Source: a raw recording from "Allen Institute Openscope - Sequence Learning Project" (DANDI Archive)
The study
Head-fixed mice on a running wheel passively watch three 2 s natural movie clips (A, B, C) while several visual cortical areas are imaged, before, during and after training on the fixed sequence A-B-C. It asks whether cortical neurons come to predict a learned sequence, and whether this is common to several areas.

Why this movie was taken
It is one of many recordings, not chosen for what it shows, from a random-order session with no earlier training on record. Awake female mouse 687158 (126 days; Cux2-CreERT2;Camk2a-tTA;Ai93) has GCaMP6f in upper-layer excitatory neurons, brighter when a cell fires. Two-photon, posteromedial visual cortex (PM), 172 µm deep, 60 min into the session. Left: fluorescence; right: dF/F against each pixel's clip median (0 to +118%); flickering speckle is noise. Pixels 1.2 µm; 142 frames, about 0.42 s apart (4 raw frames averaged), so fast events are blurred. Motion-corrected; no bleaching correction. 2 s stimuli, from C at -1.2 s: C A C A grey A grey C C C A B grey grey A C grey grey grey B A grey C A C A C grey A B A. Running, cm/s per 3 s: 41 39 32 33 14 14 22 32 38 35 30 3 21 9 19 33 34 18 10 36.

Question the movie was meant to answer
Which cells change in brightness, when, and is there any relation to the clips, grey screen or running?

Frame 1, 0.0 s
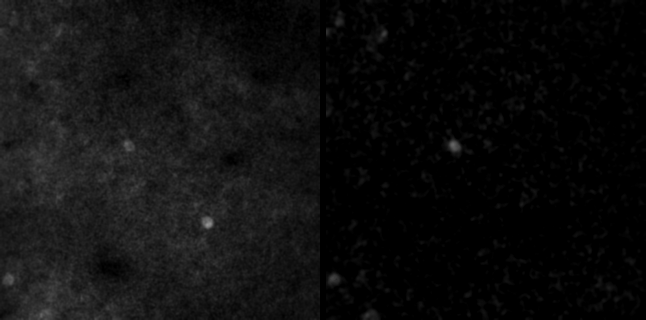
This is layer 2/3 of area PM, a higher visual area that receives input from primary visual cortex and elsewhere. Its Cux2-lineage excitatory neurons carry GCaMP6f: spikes open voltage-gated calcium channels, calcium binds the sensor, and fluorescence rises within tens to hundreds of milliseconds, then decays over roughly a second or less after a short burst. Most of the diffuse glow is probably neuropil, the mesh of labelled dendrites and axons, and the dark patches within it are probably blood vessels. In mouse visual cortex generally, firing in this layer is sparse and depends on both the image and behavioural state, so the test here is whether cells follow particular clips, grey screen or running. Order is random and no training is on record, so this can serve as a baseline for sequence learning.

Now, about 1.2 s into clip C with the mouse running fast (about 41 cm/s), only a few cells are active. One soma left of the field's centre is well above its own median, and weaker rises mark cells near the left and lower-left edges. The brightest soma, in the lower right, shows no dF/F, so it sits at or below its clip median. Its bright resting level could reflect steady high calcium or heavy sensor expression. One frame cannot separate clip from running effects.

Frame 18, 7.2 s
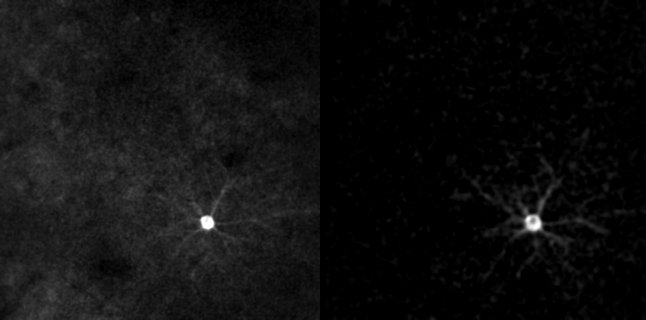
The brightest neuron, in the lower right, has just fired what is probably a strong burst of spikes. Its soma, steady through 6.7 s, now far exceeds its median, and calcium lights up branches reaching roughly 100 µm around it. These are probably basal dendrites, where backpropagating spikes open calcium channels. At rest the somatic centre is the brightest part of this cell, so its dimmer centre in dF/F fits a sensor-containing nucleus that fills with calcium slowly. Because this cell can still rise so far, its bright baseline was not sensor saturation; heavy expression remains plausible. The burst appears about 0.4 s into the first grey screen, so it may be an offset response, a response to grey or spontaneous. Running fell only from 39 to 32 cm/s.

Before this, different cells fire at particular moments of the clips. The lower-left-edge neuron bursts late in both Cs, peaking 1.6 and 1.4 s after onset (0.4 and 4.2 s), and only its decay spills into A. A neighbour about 20 µm below it rises late in both As (2.5 and 6.7 s). A soma below and left of the bright neuron and one at the bottom edge also rise in both As, more clearly in the second. Two repeats each make these candidates for clip-locked firing, not proof. The left-of-centre soma quietens by about 0.8–1.3 s.

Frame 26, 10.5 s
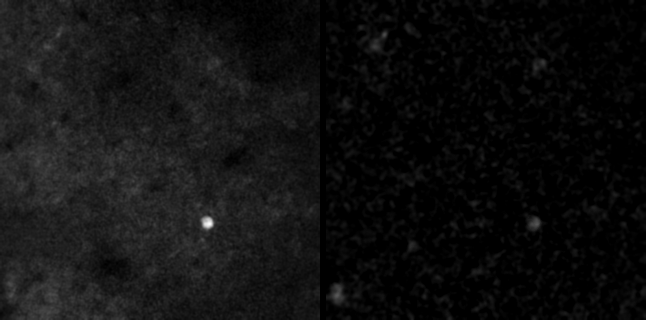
The burst of the bright lower-right neuron is over, and its calcium is being cleared. Its dendrites fade first, dimming distally by 7.6 s and nearly gone by 8.4 s, while the soma stays very bright through 8.8 s. At 10.5 s it is only modestly above its clip median but still more than half above the quiet level it held before the burst. Thin branches probably clear faster because they have more membrane, and so more pumping, per volume. The dim somatic centre catches up with its rim by 7.6 s and then outlasts it, favouring slow calcium entry into, and exit from, a sensor-containing nucleus. This probably prolongs the somatic signal, although a few later spikes could too.

Clip A returned at about 8.8 s, yet this cell keeps declining, so A does not drive it here. Other cells rise in turn and in a familiar order: the soma below and left of it at 9.3 s, 0.5 s into A; one at the lower-right edge at 9.7–10.1 s; then, at 10.5 s, the neighbour just below the lower-left-edge neuron. The first and last of these also rose in the previous As, so a response to particular moments of A is becoming more likely. The edge neuron itself, which fired late in C, stays silent. Running held near 32–33 cm/s, so speed explains little.

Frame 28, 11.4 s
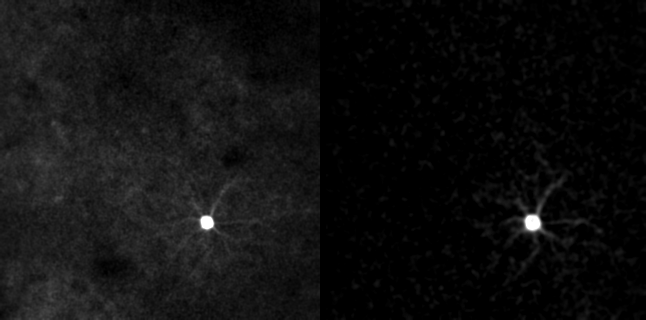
The bright lower-right neuron has fired a second strong burst, again just after a clip gives way to grey. At 10.9 s, about 0.1 s into grey, its soma was still clearing calcium from the first burst and its dendrites were silent. By 11.4 s the soma far exceeds its median and branches on all sides have filled with calcium, brightest near the soma, as expected if backpropagating spikes invade the whole tree.

Both bursts so far appear about 0.4–0.6 s after grey replaced A, whereas A giving way to C at 2.8 s evoked none. The tight timing here makes a late response to A less likely and favours a response to grey onset or to A ending into grey, perhaps through a luminance or contrast change or release from inhibition. Two events are few, and coincidence remains possible. Grey after B would test whether A matters. Running averaged about 33 cm/s, so speed alone explains little.

One soma above it rises only at 10.9 s, and the late-A neighbour of the lower-left-edge neuron fades, so this burst is not shared across the field.

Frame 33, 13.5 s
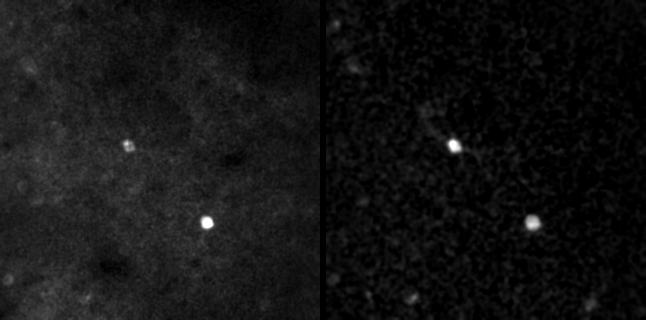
As clip C follows grey, activity passes from the bright lower-right neuron to other cells. A soma left of centre, the one raised during C at 0.0 s, starts to brighten at 13.0 s, about 0.2 s into C. By 13.5 s it is strongly raised and calcium faintly marks its proximal dendrites, which suggests several spikes. Weaker rises appear at 13.5 s in somata near the upper-left, lower-left and lower-right edges. The neuropil also brightens by about 5% across the field from its level in grey, so C's onset probably recruits local axons and dendrites more widely than it recruits somata.

Running has also fallen, from about 33 to 14 cm/s, so a state change could contribute. The same soma rose only faintly for C at 2.8 s, so any C response varies greatly in strength; two more Cs follow directly.

The lower-right neuron's dendrites fade by 11.8 s and partly brighten again at 12.2 s, probably from a few more spikes. Its soma then declines through C's onset, so C has not re-excited it.

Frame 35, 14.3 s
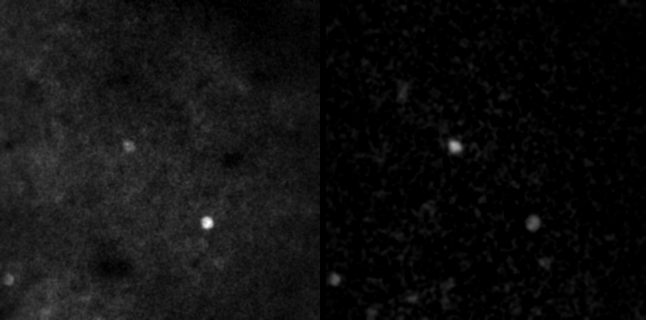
The C-associated activity is already subsiding about 1.5 s into the clip, so the left-of-centre neuron probably fired a short burst rather than throughout C. Its soma dims steadily from 13.5 to 14.3 s and its faint proximal dendrites are essentially lost, as expected when calcium entry stops and pumps take over, although a few further spikes could be hidden in the decay. A burst early in C would also fit this cell's raised level at 0.0 s, 1.2 s into an earlier C, although C at 2.8 s raised it only faintly. The C starting at 14.8 s will test this with running still near 14 cm/s.

The weaker somatic rises at 13.5 s largely vanish by 13.9 s and the neuropil returns to its usual level by 14.3 s, so the recruitment at C's onset was brief. The lower-left-edge soma instead rises at 14.3 s, 1.5 s into C. Its bursts in the two earlier Cs peaked at 1.4–1.6 s and it was silent late in every A so far, so it is a good candidate for a late moment of C. The lower-right neuron's soma keeps clearing calcium, with no new burst.

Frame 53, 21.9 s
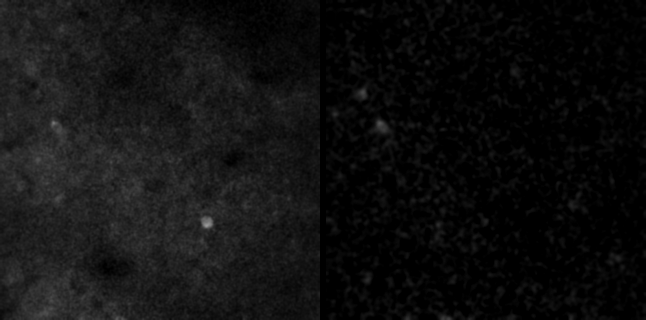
The three consecutive C clips draw three separate responses from the lower-left-edge neuron. Its calcium peaks near 15.1, 16.4 and 18.5 s, each time after rising late in one C, with partial clearance between. The steps match the clip rather than one sustained discharge, and the response shrinks in the third C, perhaps through adaptation. With bursts late in both earlier Cs and silence late in the As so far, firing late in C is now likely, at both fast and slow running.

The left-of-centre neuron rises only faintly at 15.1 and 17.2 s, so its early-C response is far weaker than at 13.5 s; adaptation or the preceding grey could explain that. Another soma, well left of the bright neuron and below its level, rises early in the second and third Cs (15.6 and 17.2–17.7 s).

When A follows, its own cells fire: the soma below and left of the bright neuron at 19.4 s, an upper-right soma at 19.8 s, one at the bottom edge at 20.2 s, and the edge neuron's lower neighbour at 20.6 s. All four occupy similar times in earlier As. An upper-left soma rises in B.

The lower-right neuron clears slowly, reaching its pre-burst level only near 19 s. It shows no burst 1.1 s after A gives way to B, so A ending is insufficient; grey remains the better candidate.

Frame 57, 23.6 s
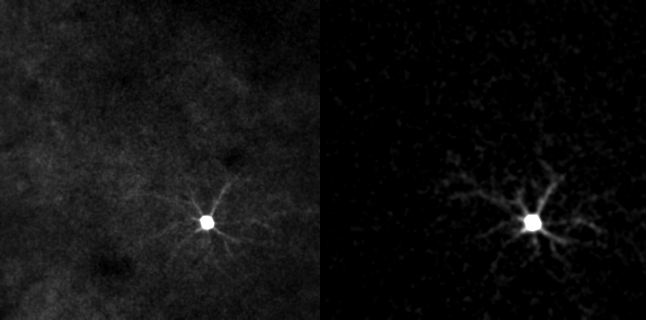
The bright lower-right neuron fires a third strong burst, this time after B gives way to grey, so neither A nor its ending is required. All three grey onsets so far have been followed by a burst within about 0.8 s, which strengthens a grey-onset or general clip-offset response. Three events still cannot exclude chance, and all occurred at 32–33 cm/s. That speed alone is not sufficient, since the cell was quiet late in B.

At 23.1 s, about 0.3 s into grey, calcium is raised in a ring around a dim somatic centre, with a small patch along what becomes a lit dendrite. By 23.6 s the whole soma and branches on all sides are bright. This supports slower calcium entry into the nucleus, followed by more spikes that probably invade the dendrites.

Late in B, several left-side and central somata rise weakly in turn, but they are quiet by 23.6 s, so the burst is not shared. The next grey, following grey, will help separate onset from grey itself.

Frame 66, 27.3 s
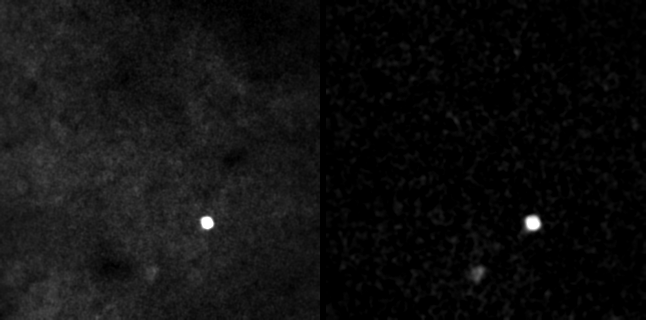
Grey that continues does not trigger a new full burst in the bright lower-right neuron at its onset, which favours a response to the change into grey over a response to grey itself. After the third burst, its dendrites retain calcium only near the soma by 24.4 s and are almost dark by 24.8 s, when the second grey begins. Its soma then dims a little through 26.1 s, so calcium is being cleared.

The neuron does fire again while the second grey is still on. By 26.5 s, 0.3 s before A begins, its soma re-brightens and proximal branches light faintly, probably from fewer spikes; by 26.9 s the branches have nearly faded, and the soma dims by 27.3 s. Its firing is therefore not confined to grey onset. Running, near 38 cm/s, may add drive.

A soma below and left of it rises at 27.3 s, about 0.5 s into A. It is the same cell that rose in all four earlier As, faintly in the first. Three of those As followed C rather than grey, so the clip itself, rather than the step from grey, is its likely drive. It stays quiet in the Bs, Cs and greys shown so far.

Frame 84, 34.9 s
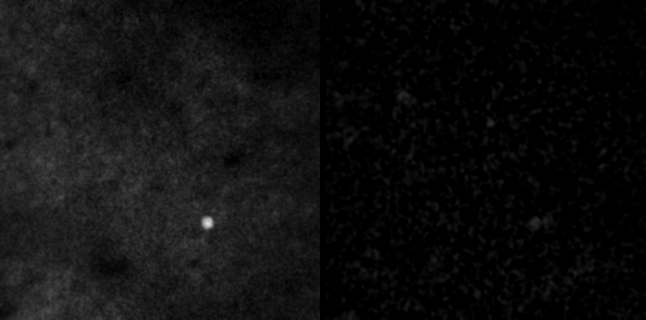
The bright lower-right neuron fires a fourth burst, this time after C gives way to grey. It has now responded after each of the three clips, so a general clip-offset or grey-related response is the best reading. Its soma fades through A and is nearly at its median 1.1 s into C, with no burst seen at the A-to-C change. At 31.1 s, 0.3 s into grey, calcium fills the somatic rim slightly ahead of the centre and faintly marks proximal dendrites; by 31.6 s the branches are lit on all sides. By 32.4 s the whole soma is bright but the dendrites are dark, as expected if they clear first.

The soma then dims across the next grey change, with no renewed burst through 34.9 s. Running collapses to about 3 cm/s from 33 s, which could also reduce drive. The third grey has only just begun.

The clip cells keep their places. A bottom-edge soma fires late in A (28.2 s), and the lower-left-edge neuron bursts at 30.3 s, 1.5 s into C, for the sixth C in a row. An upper-left soma is raised on and off through the second grey, from 33.2 to 34.5 s, and its cause is unclear.

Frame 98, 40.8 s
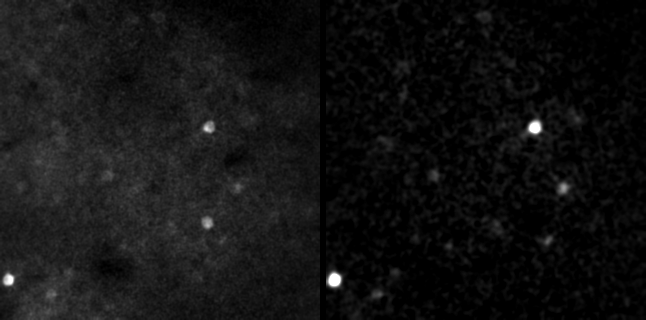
The bright lower-right neuron fires a fifth strong burst, this time deep inside grey. Its soma is still clearing at 35.8 s, but by 36.2 s, 1.4 s into the third grey and 0.6 s before B, calcium fills the rim ahead of the centre and enters proximal dendrites; at 37.0 s the whole soma is bright. A fast B response is therefore excluded, and so is a response tied only to grey onset, since grey had lasted over 5 s. The firing at 26.5 s also came late in grey. Running resumes at about this moment (from 3 to 21 cm/s), so arousal or locomotor drive could have helped. Calcium then clears from dendrites before soma, which is near its median by 40.0 s.

Two left-side somata fire at 38.3 s, 1.5 s into B. The same two rose more weakly at 22.3 s, also 1.5 s into B, which suggests a late moment of B drives them.

By 40.8 s a soma above the lower-right neuron and the lower-left-edge neuron rise strongly, with weaker cells. Grey is only just starting, so late A is the likelier time of firing. This is the edge neuron's first burst outside C; at 10.5 s its lower neighbour had risen instead. Spontaneous firing or a shared input remain possible.

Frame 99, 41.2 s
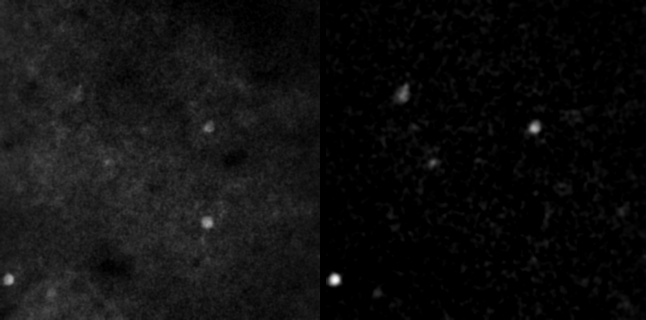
The cells active late in A are clearing calcium just after grey begins, while a different pair rises. Within 0.4 s the soma above the lower-right neuron loses much of its dF/F, the weaker cells to the right fade almost completely, and the lower-left-edge soma dims more slowly. That fits short bursts that ended near the offset of A, the edge cell probably firing more or later.

An upper-left neuron now brightens, its soma tapering on one side as if a proximal dendrite has filled too. It is the cell that was raised during grey at 33.2–34.5 s and more faintly late in A at 40.4 s, so grey is a possible but unproven drive. Left of centre, one soma fades as another about one cell body away rises. Both lie some 40 µm from the early-C neuron, so they are separate cells. Spontaneous firing could explain these rises; one event cannot decide.

The bright lower-right neuron shows no clear somatic rise 0.4 s into grey, although earlier onsets gave one by 0.3–0.6 s. A burst may still come, but if not, grey onset is not a reliable trigger.

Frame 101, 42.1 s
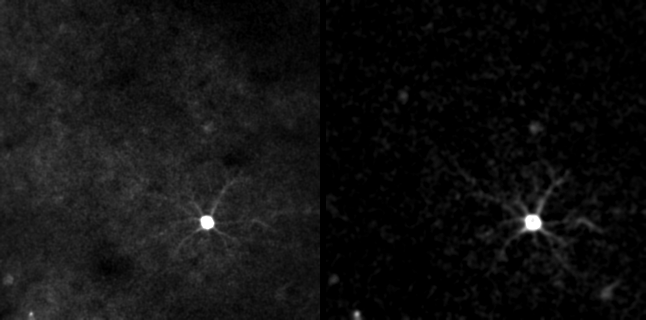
The bright lower-right neuron fires its sixth strong burst, again on grey but later than after most clip offsets. Its soma and branches show no clear rise at 41.7 s, 0.9 s into grey. By 42.1 s calcium fills the soma, except for a slightly dim spot at its centre, and dendrites on all sides, so the spikes probably invaded the whole tree.

The four bursts that followed a clip directly had appeared within about 0.6 s, so this one fits a tightly timed offset response less well. With the firing inside later greys at 26.5 and 36.2 s, it suggests grey makes firing more likely at variable delays, perhaps by releasing inhibition; my earlier preference for the transition over grey itself was too strong. Running rises from about 9 to 19 cm/s around now, and may contribute as at 36.2 s.

The somata raised late in A and the upper-left soma keep fading, while cells at the bottom-left and lower-right edges begin rising by 41.7 s, before this burst becomes visible.

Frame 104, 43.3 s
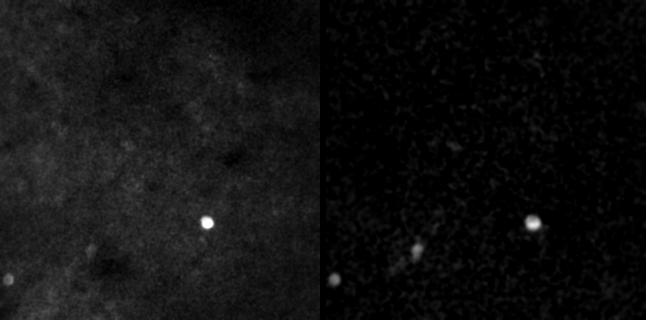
As grey gives way to C at about 42.8 s, the bright lower-right neuron stops its burst and a different pair becomes active. Its dendrites are already reduced to proximal stubs at 42.5 s and are almost dark by 42.9 s, while the soma fills fully to its centre and then dims clearly by 43.3 s. The clip change has not visibly re-excited it.

By 43.3 s, 0.5 s into C, the lower-left-edge soma rises again after nearly reaching its median, so it has probably fired new spikes, earlier in C than usual. A soma well left of the bright neuron and a little below its level also rises, with a fainter tail that may be a proximal dendrite. It lies about 80 µm from the soma that fires in A. This is instead the cell that rose early in C at 15.6 and 17.2–17.7 s, and faintly at 3.4 and 29.4 s. Since two of those Cs followed another C, the clip rather than the step from grey is its likely drive.

The bottom-left and lower-right edge cells fade, consistent with brief firing. Running near 19 cm/s is far from the roughly 39 and 14 cm/s of its earlier events, so speed does not explain this cell.

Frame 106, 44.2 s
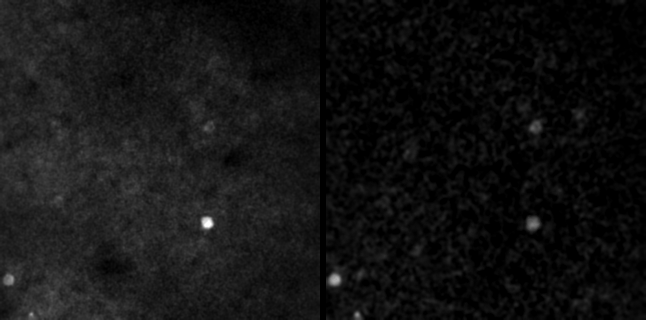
Late in clip C, the lower-left-edge soma fires again, as it has late in all six earlier Cs. It dims slightly at 43.8 s and brightens again by 44.2 s, 1.4 s into C, suggesting new spikes on top of its early rise. Its burst at 40.8 s remains the only one after A, so late C is its most regular drive, but not its only one.

The soma above the lower-right neuron becomes active with it, going from no clear signal to a modest rise, with a slightly dim centre that fits early calcium entry around a nucleus. The two also rose together at 18.5 and 40.8 s and weakly at 30.3 s, but this soma was silent in several other late Cs. Partly shared input near the end of C, with variable strength, would fit; spontaneous co-firing is possible. A soma at the bottom-left edge rises too.

The early-C soma to the left of the bright neuron is mostly faded by 43.8 s and barely detectable by 44.2 s, so its firing was brief and close to C's onset. The bright neuron's soma keeps clearing calcium, with no sign that C re-excites it.

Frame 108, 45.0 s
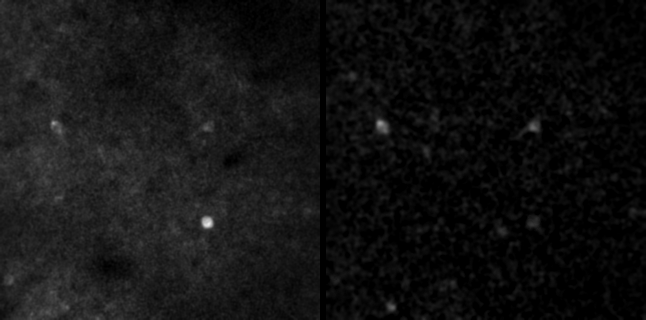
As clip C ends and A begins at 44.8 s, the pair active late in C falls quiet at different times. The soma above the lower-right neuron peaks at 44.6 s, its dim centre now filled, which supports further spikes late in C; the neuropil also peaks then. By 45.0 s it has lost over half its dF/F. The lower-left-edge soma is already fading at 44.6 s and is near its median by 45.0 s, so any shared drive did not keep the two locked together.

At 45.0 s the upper soma shows a thin process that was not clear at its peak. This may be a proximal dendrite filled by late spikes. Running is rising from about 19 toward 33 cm/s, but the tissue pattern stays in register.

An upper-left neuron brightens 0.2 s into A. It is not the tapered cell of 41.2 s, which lies about 45 µm away, but one that rose in B at 21.9 s and faintly just after an A onset at 39.1 s, so its drive is unclear. A faint soma just left of the bright neuron also rises, as one did at A's onset at 18.9 s; it is separate from the A-responsive soma below and left, which is still quiet. The bright neuron keeps clearing calcium.

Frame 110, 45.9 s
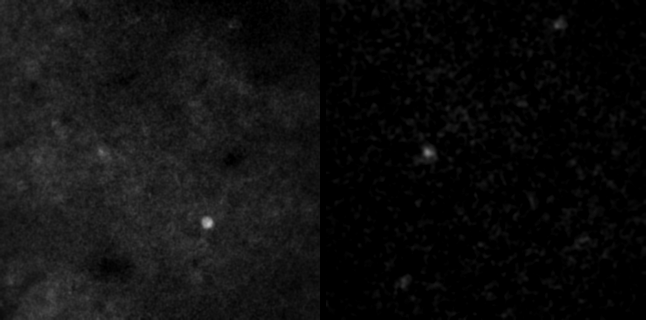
The clip A activity passes to different cells, with a near-silent moment between. By 45.4 s, 0.6 s into A, the upper-left neuron is almost back at its median and the soma above the lower-right neuron has lost its signal, process included. The fall is steep, but fits calcium clearance after a short burst: the tissue pattern is as well matched to its average here as anywhere, so a shift of the imaging plane is not needed to explain it. The A-responsive soma below and left of the bright neuron stays quiet, its first clear failure in seven As, so its response to A is frequent but not certain.

By 45.9 s a soma left of centre rises strongly, probably through new spikes; a trace at the same place at 45.0 s was near noise. It lies about 30 µm from the early-C neuron that fired at 13.5 s, so it is a different cell. An upper-right soma rises weakly at 45.9 s, 1.1 s into A, close to its timing in earlier As, and one soma near the bottom left also brightens. Faster running (19 to 33 cm/s) has not recruited the field broadly, and the bright neuron reaches its median without a new burst.

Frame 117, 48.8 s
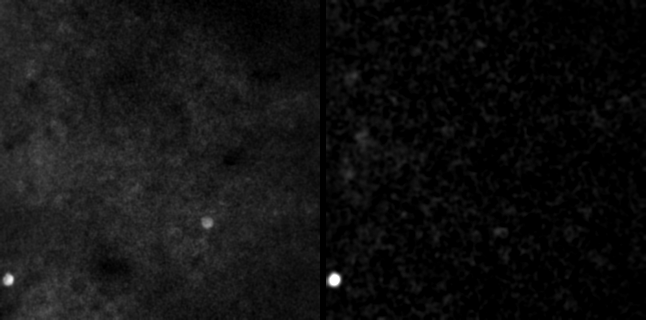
A soma at the lower-left edge, the one that fires late in each C, has just fired another very strong burst, about equal to its burst at 40.8 s. It is near its median at 48.0 s, then by 48.4 s outshines the bright lower-right neuron and exceeds the dF/F range. It stays very bright at 48.8 s, slightly reduced, as expected if calcium clearance has begun.

The burst falls 1.2–1.6 s into C, before A begins at 48.8 s, and extends its late-C firing to every C shown so far. Its occasional partner, the soma above the bright neuron, stays quiet, so this drive is not always shared. Running is steady near 33–34 cm/s, whereas earlier late-C bursts came at 14 to 41 cm/s, so speed is not what sets them. No dendrites light up; they may lie outside the field or plane. The field does not move at this moment, so firing is the better explanation.

Before this, the field is nearly silent: the left-of-centre soma's signal is lost by 46.3 s and returns only as a trace at 47.1–47.5 s, and few other cells rise. The bright neuron dims further through A and C without a burst, consistent with its link to grey.

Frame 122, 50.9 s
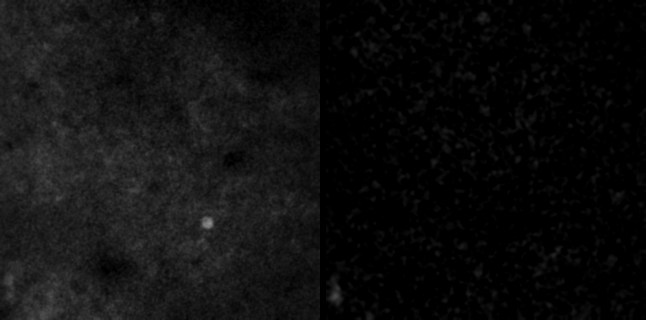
As A replaces C, the lower-left-edge neuron stops its large burst and clears its calcium, losing about half of what remains in each 0.4 s step. Its soma dims from 48.8 s and is near its median by 50.1 s. That smooth decay favours real spiking over a movement artefact.

The soma below and left of the bright neuron takes over, rising by 49.2 s, 0.4 s into A, with a short process pointing up and to the right that may be a proximal dendrite. It is brightest at 49.6 s, still raised at 50.5 s and nearly gone by 50.9 s, so it probably fired several spikes. It has now risen in seven of eight As, whether C, grey or B came before, and in no other clip, so early to middle A is its likely drive.

The neighbour about 20 µm below the edge neuron appears at 50.5 s, 1.7 s into A, as it did at 2.5, 6.7, 10.5 and 20.6 s. It fires late in A, whereas the edge neuron usually fires late in C: adjacent cells prefer different moments of different clips. Running stays near 34 cm/s, and the bright neuron does not burst.

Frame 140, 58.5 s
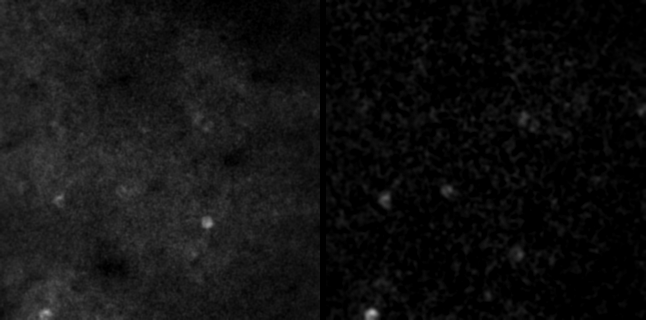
The bright lower-right neuron lets a whole grey period pass without a burst, the clearest exception to its link with grey. Its soma stays at its quiet level in every frame from 52.8 to 54.8 s and through the A and B that follow. Running was slowing from 18 to 10 cm/s, and this cell also stayed quiet for much of the slow stretch at 33–36 s. Grey may therefore drive it better when locomotion raises excitability, though this is a guess.

The lower-left-edge neuron again fires late in C, from 52.2 s, and peaks at 53.0 s, just into grey; it has now done so in all nine Cs. The soma above the bright neuron joins it at 52.6 s, and the left-of-centre neuron rises early in the same C (51.3 s). During grey, an upper-left soma not prominent before brightens at 53.4 s and an upper-right one climbs to 54.7 s.

In A, the upper-right A cell rises again (55.5–56.0 s) and the edge neuron's neighbour follows at its end, while the A soma below the bright neuron barely responds. At 58.5 s, 1.7 s into B, the same two left-side somata that fired late in both earlier Bs rise for a third time, with a bottom-left-edge soma that had also risen late in C. These returns came at running from about 21 to 36 cm/s.

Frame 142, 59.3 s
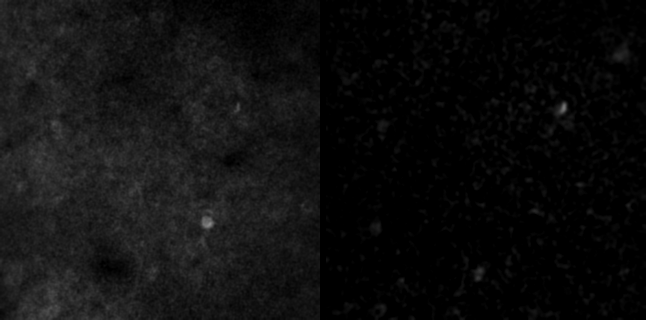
A's onset passes activity to another small, mostly different set of cells. The somata raised late in B, including the bottom-left-edge neuron, fade by 58.9 s, 0.1 s into A, as calcium is cleared after short firing. A lower-left soma rises in that same frame, too early for A to be its likely drive, and is fading by 59.3 s. The same soma rose at 22.7–23.1 s as an earlier B ended, so the last moments of B, or its offset, fit better.

By 59.3 s, 0.5 s into A, an upper-right neuron has probably fired. Its crescent of calcium fits a cytoplasmic rim beside a nucleus, or a soma only grazed by the plane. It was also active in grey at 53.9–54.7 s, so A is not required. The soma below and left of the bright neuron rises weakly at its usual delay in A, its eighth rise in ten As. A nearer one, active late in B, is a separate cell.

Running stays near 36 cm/s, so speed does not explain the turnover. The bright neuron remains silent: its link with grey, with bursts in five of six grey stretches, stands beside several cells that return at the same moment of A, B or C, so part of this turnover is the clips being played out across the population.

